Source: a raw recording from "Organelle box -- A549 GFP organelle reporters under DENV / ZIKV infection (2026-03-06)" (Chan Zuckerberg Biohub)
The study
Live human lung adenocarcinoma A549 cells, each well carrying one GFP-tagged organelle marker, were imaged in 3D every 6 h on a spinning-disk confocal. There were two uninfected wells plus Dengue-infected and Zika-infected wells. Filming began a few hours after virus was added to the infected wells; no dose is given.

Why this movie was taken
It is one uninfected control field (well B3) among 17 control, 9 Dengue and 9 Zika fields with this marker, for comparison with infected wells. Left: GFP-tagged VPS35, a marker for retromer/endosomes, as a maximum projection that may not span the full cell depth. Right: label-free phase, one plane, reconstructed from brightfield. There are only 4 frames, at 0, 6, 12 and 18 h after the first; cells can move, divide or detach unseen between them. Scale 0.353 µm per pixel. Fluorescence is reduced in size and shown at gamma 0.7 with fixed contrast, so the brightest parts can saturate. Bleaching, drift and focus are uncorrected. No channel reports infection, and fields of one well may overlap. The field was not chosen for what it shows.

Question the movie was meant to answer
Without virus, how do the VPS35-GFP signal and the cells' appearance compare from frame to frame over 18 h, if they differ at all?

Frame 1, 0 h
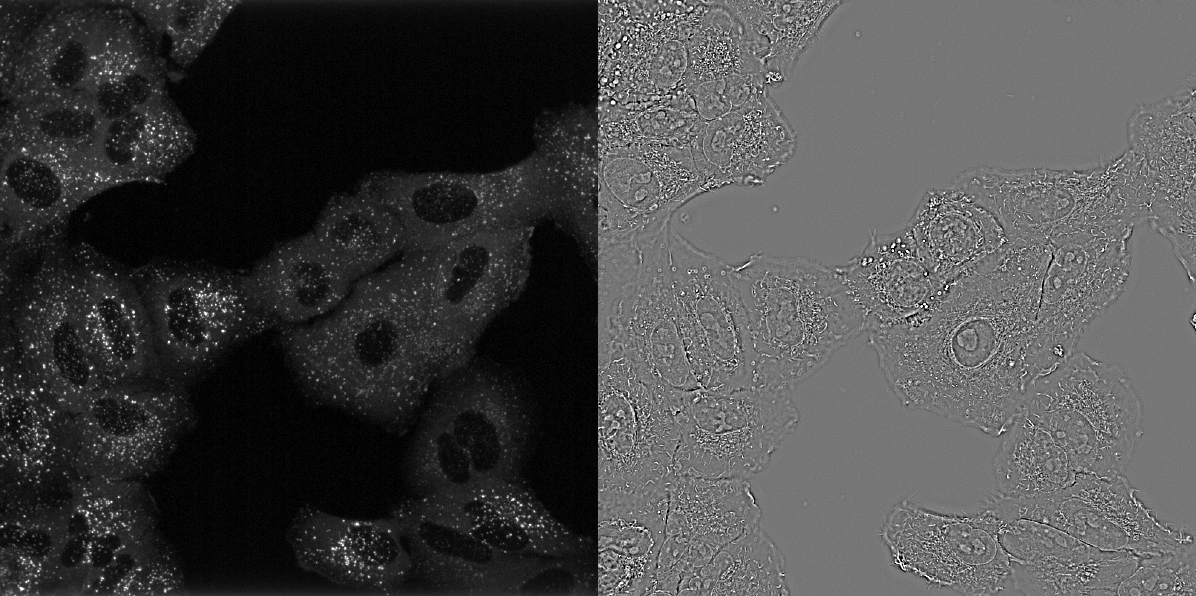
These A549 lung carcinoma cells sort endosomal cargo with retromer, whose core subunit VPS35 carries the GFP. From other work, VPS35 joins VPS26 and VPS29 in the cytosol and is recruited to endosomes by Rab7 and sorting nexins. There it helps send receptors back to the Golgi or plasma membrane, sparing them from lysosomal degradation. The signal therefore reports both membrane-bound retromer (puncta) and an unbound pool (haze), but not sorting activity itself. This uninfected field will show how much that distribution varies without virus, the baseline for judging any change in Dengue or Zika wells.

At the start, both pools are present: every well-seen cell has VPS35 puncta over a diffuse cytoplasmic signal that is largely excluded from the nucleus. Spots over the dark nuclei probably sit above or below them, merged by the projection. Some cells gather bright puncta beside the nucleus, probably where microtubules converge and carry endosomes inward, while others, including the large spread cells in the central island, scatter smaller, dimmer ones. Neighbours thus already differ without infection, perhaps through expression level or endosome load. The cells are flat and attached in islands with open substrate between them, with nucleoli visible in phase and no obvious rounded mitotic or dying cells.

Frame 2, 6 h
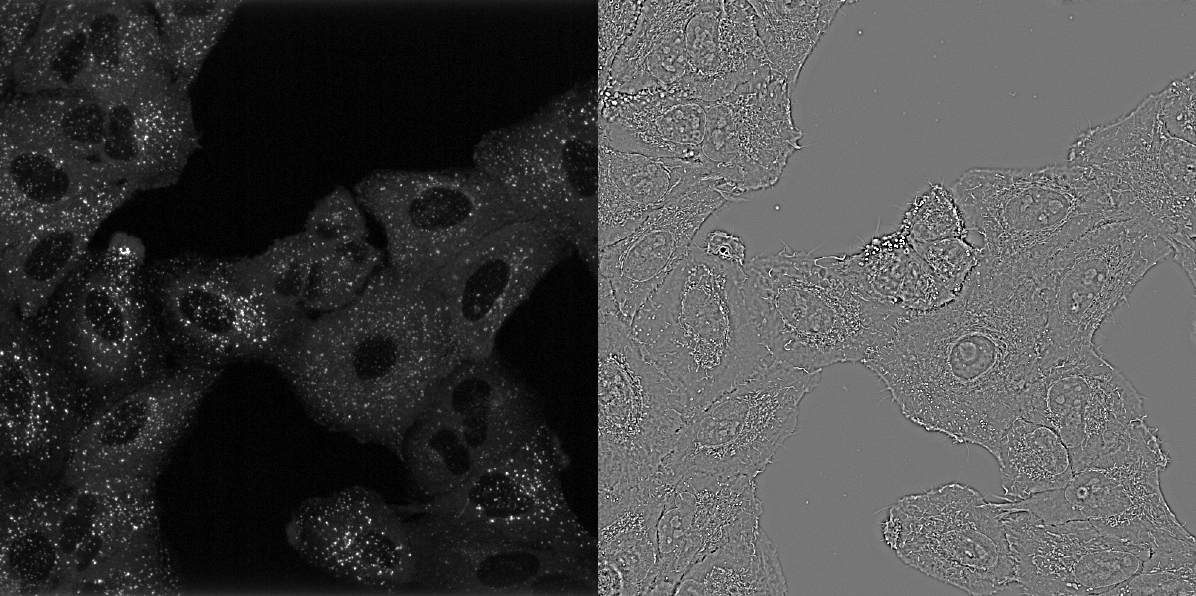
The uninfected culture is proliferating as well as crawling. The small pair in the central island had one nucleus per cell at 0 h. Phase now shows four smaller nuclei in the same patch, divided by new cell borders and sharing the same coarse granules. Both cells therefore very probably divided in these 6 h, although mitosis itself was missed. Each daughter has VPS35 puncta and haze, so both pools were passed on. The group has also drawn away from its neighbour, opening a gap.

Elsewhere VPS35 layout seems to follow each cell's own state. The bridging cell, apparently the same one, still holds its dense puncta on the same side of a reoriented nucleus, and the large central cell keeps fine, scattered ones. Since single endosomes move within seconds to minutes, cell organisation, such as microtubule layout, probably maintains the pattern.

Cells in the left group extend into the open bay. One now has a small, ruffled lobe at its free edge, where bright VPS35 rings a phase-dark vesicle 2-3 µm wide and puncta trail toward the nucleus. This is probably a large endosome or macropinosome in a ruffling or retracting protrusion, though an overlying cell fragment is possible.

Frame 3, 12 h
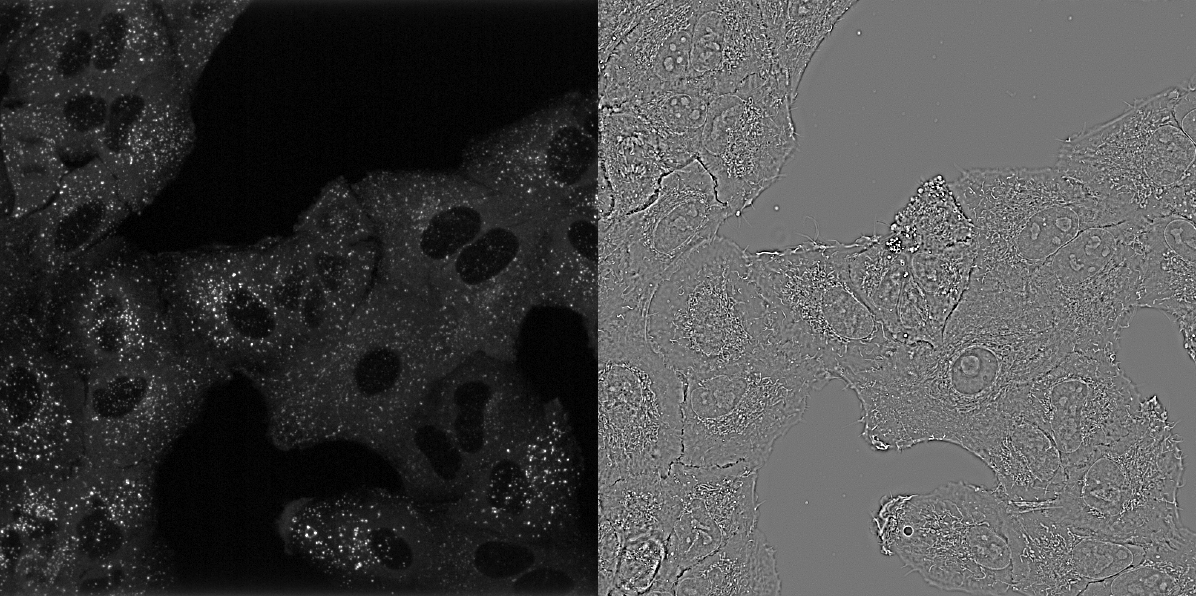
One uninfected cell is caught in anaphase. In the left group, two parallel chromosome plates with trailing arms lie about 10-11 µm apart, each a dark band in VPS35 because chromatin excludes it. Retromer keeps both pools during this division: haze fills the cell between and around the plates, and puncta remain dispersed between and beside them rather than gathering poleward. The cell stays broad and attached, with little of the rounding often seen in mitosis.

Other cells keep crawling and close some gaps. The bare slit beside the small central group, still four nuclei, has closed, and cells have narrowed the gap at the right. The bridging cell keeps its dense VPS35 cluster, but its nucleus has shifted about 17 µm toward the central island and the cluster now lies on the opposite side. The endosomes probably follow the microtubule centre, which can change position relative to the nucleus during migration.

In the lone-edged cell, bright VPS35 patches form a ring exactly around a round phase vesicle, about 3 µm wide, behind a ruffled edge. This is probably a macropinosome carrying retromer on its membrane. The lobe seen at 6 h is gone and its probable parent cell is flat and intact, which fits retraction, though a detached fragment remains possible.

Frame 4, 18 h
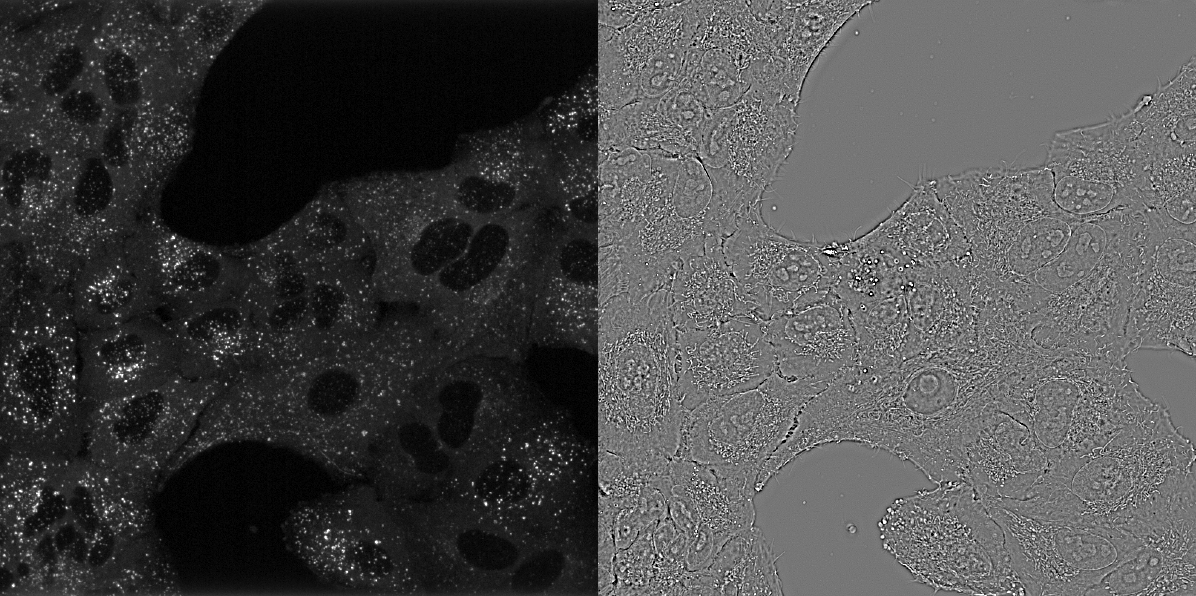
The uninfected culture has probably grown by further division as well as crawling. Where the bridging cell and its left-hand neighbour each held one dense VPS35 region, there are now four smaller cells, each with a compact juxtanuclear cluster. In both pairs the clusters lie mostly on the sides facing away from the partner, as expected if endosomes gather at daughter centrosomes that have just left opposite spindle poles. That link is tentative: the probable daughters at 6 h showed no consistent outward bias, nor did puncta gather poleward in the anaphase cell at 12 h. These two mitoses fell between frames, so migration of similar cells into the area remains possible. The anaphase figure is gone and its surroundings hold only interphase nuclei, as expected after completed mitosis, though its daughters cannot be identified with certainty.

The large central cell keeps fine, scattered puncta while spreading leftward to help fill the bay's upper arm. Free edges follow smooth, concave arcs, probably under actomyosin tension. In the lone-edged cell, the VPS35-ringed vesicle is no longer evident, so it probably shrank, fused or moved within 6 h, and coarse phase granules now line the formerly ruffled edge. Without virus, then, both retromer pools persist, but their layout changes considerably from cell to cell.

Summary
A549 cells keep retromer in two pools, membrane-bound on endosomes and unbound in the cytosol. VPS35-GFP showed both, as puncta over a haze, at 0, 6, 12 and 18 h, including in a cell caught in anaphase. Cell organisation, probably the microtubule network, seems to set where endosomes gather: some cells kept dense juxtanuclear clusters, while the large central cell kept fine, scattered puncta throughout.

The culture meanwhile proliferated and spread. By 6 h the small central pair had become four cells, very probably by two unseen divisions, and a left-hand cell carried a lobe with VPS35 around a phase-dark vesicle, gone by 12 h. At 12 h a cell in the left group was in anaphase, the bridging cell's cluster lay on the other side of its nucleus, and the lone-edged cell had a VPS35 ring around a 3 µm vesicle, no longer evident at 18 h. By 18 h four smaller cells occupied the area of the bridging cell and its neighbour, probably after more divisions. Cells covered about 62% of the field at 0 h and 77% at 18 h.

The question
The movie answers partly. All four frames show puncta and haze, largely excluded from nuclei, with no field-wide trend: detected puncta stayed at about 61-67 per 1000 µm² of cell area, and haze varied by under 10%. Two other control fields, one from the other uninfected well, behaved similarly (about 52-69 per 1000 µm²). Individual cells do change: the bridging cell's cluster moved between 6 and 12 h, and VPS35-ringed vesicles appeared in single frames. In phase, cells stayed mostly flat and attached, without widespread rounding or death, and became more crowded through division and spreading. Changes of a few per cent remain unresolved, given bleaching, focus and display scaling. Three fields from two wells cannot set the control range, and frames 6 h apart cannot show retromer dynamics.

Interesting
1. The probable daughters at 18 h have VPS35 clusters mostly facing away from their partners, but those at 6 h do not, and puncta in the anaphase cell were not gathered poleward. In U2OS cells, RAB5 endosomes cluster at spindle poles before nuclear envelope breakdown, then move along the metaphase spindle (PMC6163544). Retromer endosomes may regather at centrosomes only some time after mitosis. Confidence is moderate to high for division, low for the mechanism. Imaging every few minutes with a centrosome marker, with and without brief nocodazole, would test it.

2. The small central pair, then its probable daughters, contain coarse phase granules at every time point, which meet VPS35 puncta no more often than chance. They could be lipid droplets, lysosomes or lamellar bodies. Lipid droplets are plausible: in one A549 study, lipid bodies were uniform droplets at day 11 and multilamellar only by day 21 (PMC5085087). Identity is uncertain. Lipid dye, LysoTracker and ABCA3 staining would distinguish them.

3. Twice, in the lobe at 6 h and the lone-edged cell at 12 h, VPS35 ringed a phase vesicle near a ruffled edge. These are probably macropinosomes; in RPE-1 cells, VPS35 marks tubules leaving macropinosomes (PMC8325962). Confidence is high that VPS35 surrounds the vesicles, moderate for their origin. Fluorescent dextran uptake with fast imaging, with and without the macropinocytosis inhibitor EIPA, would test it. Infected wells should be checked for the same rings before reading them as a viral effect.

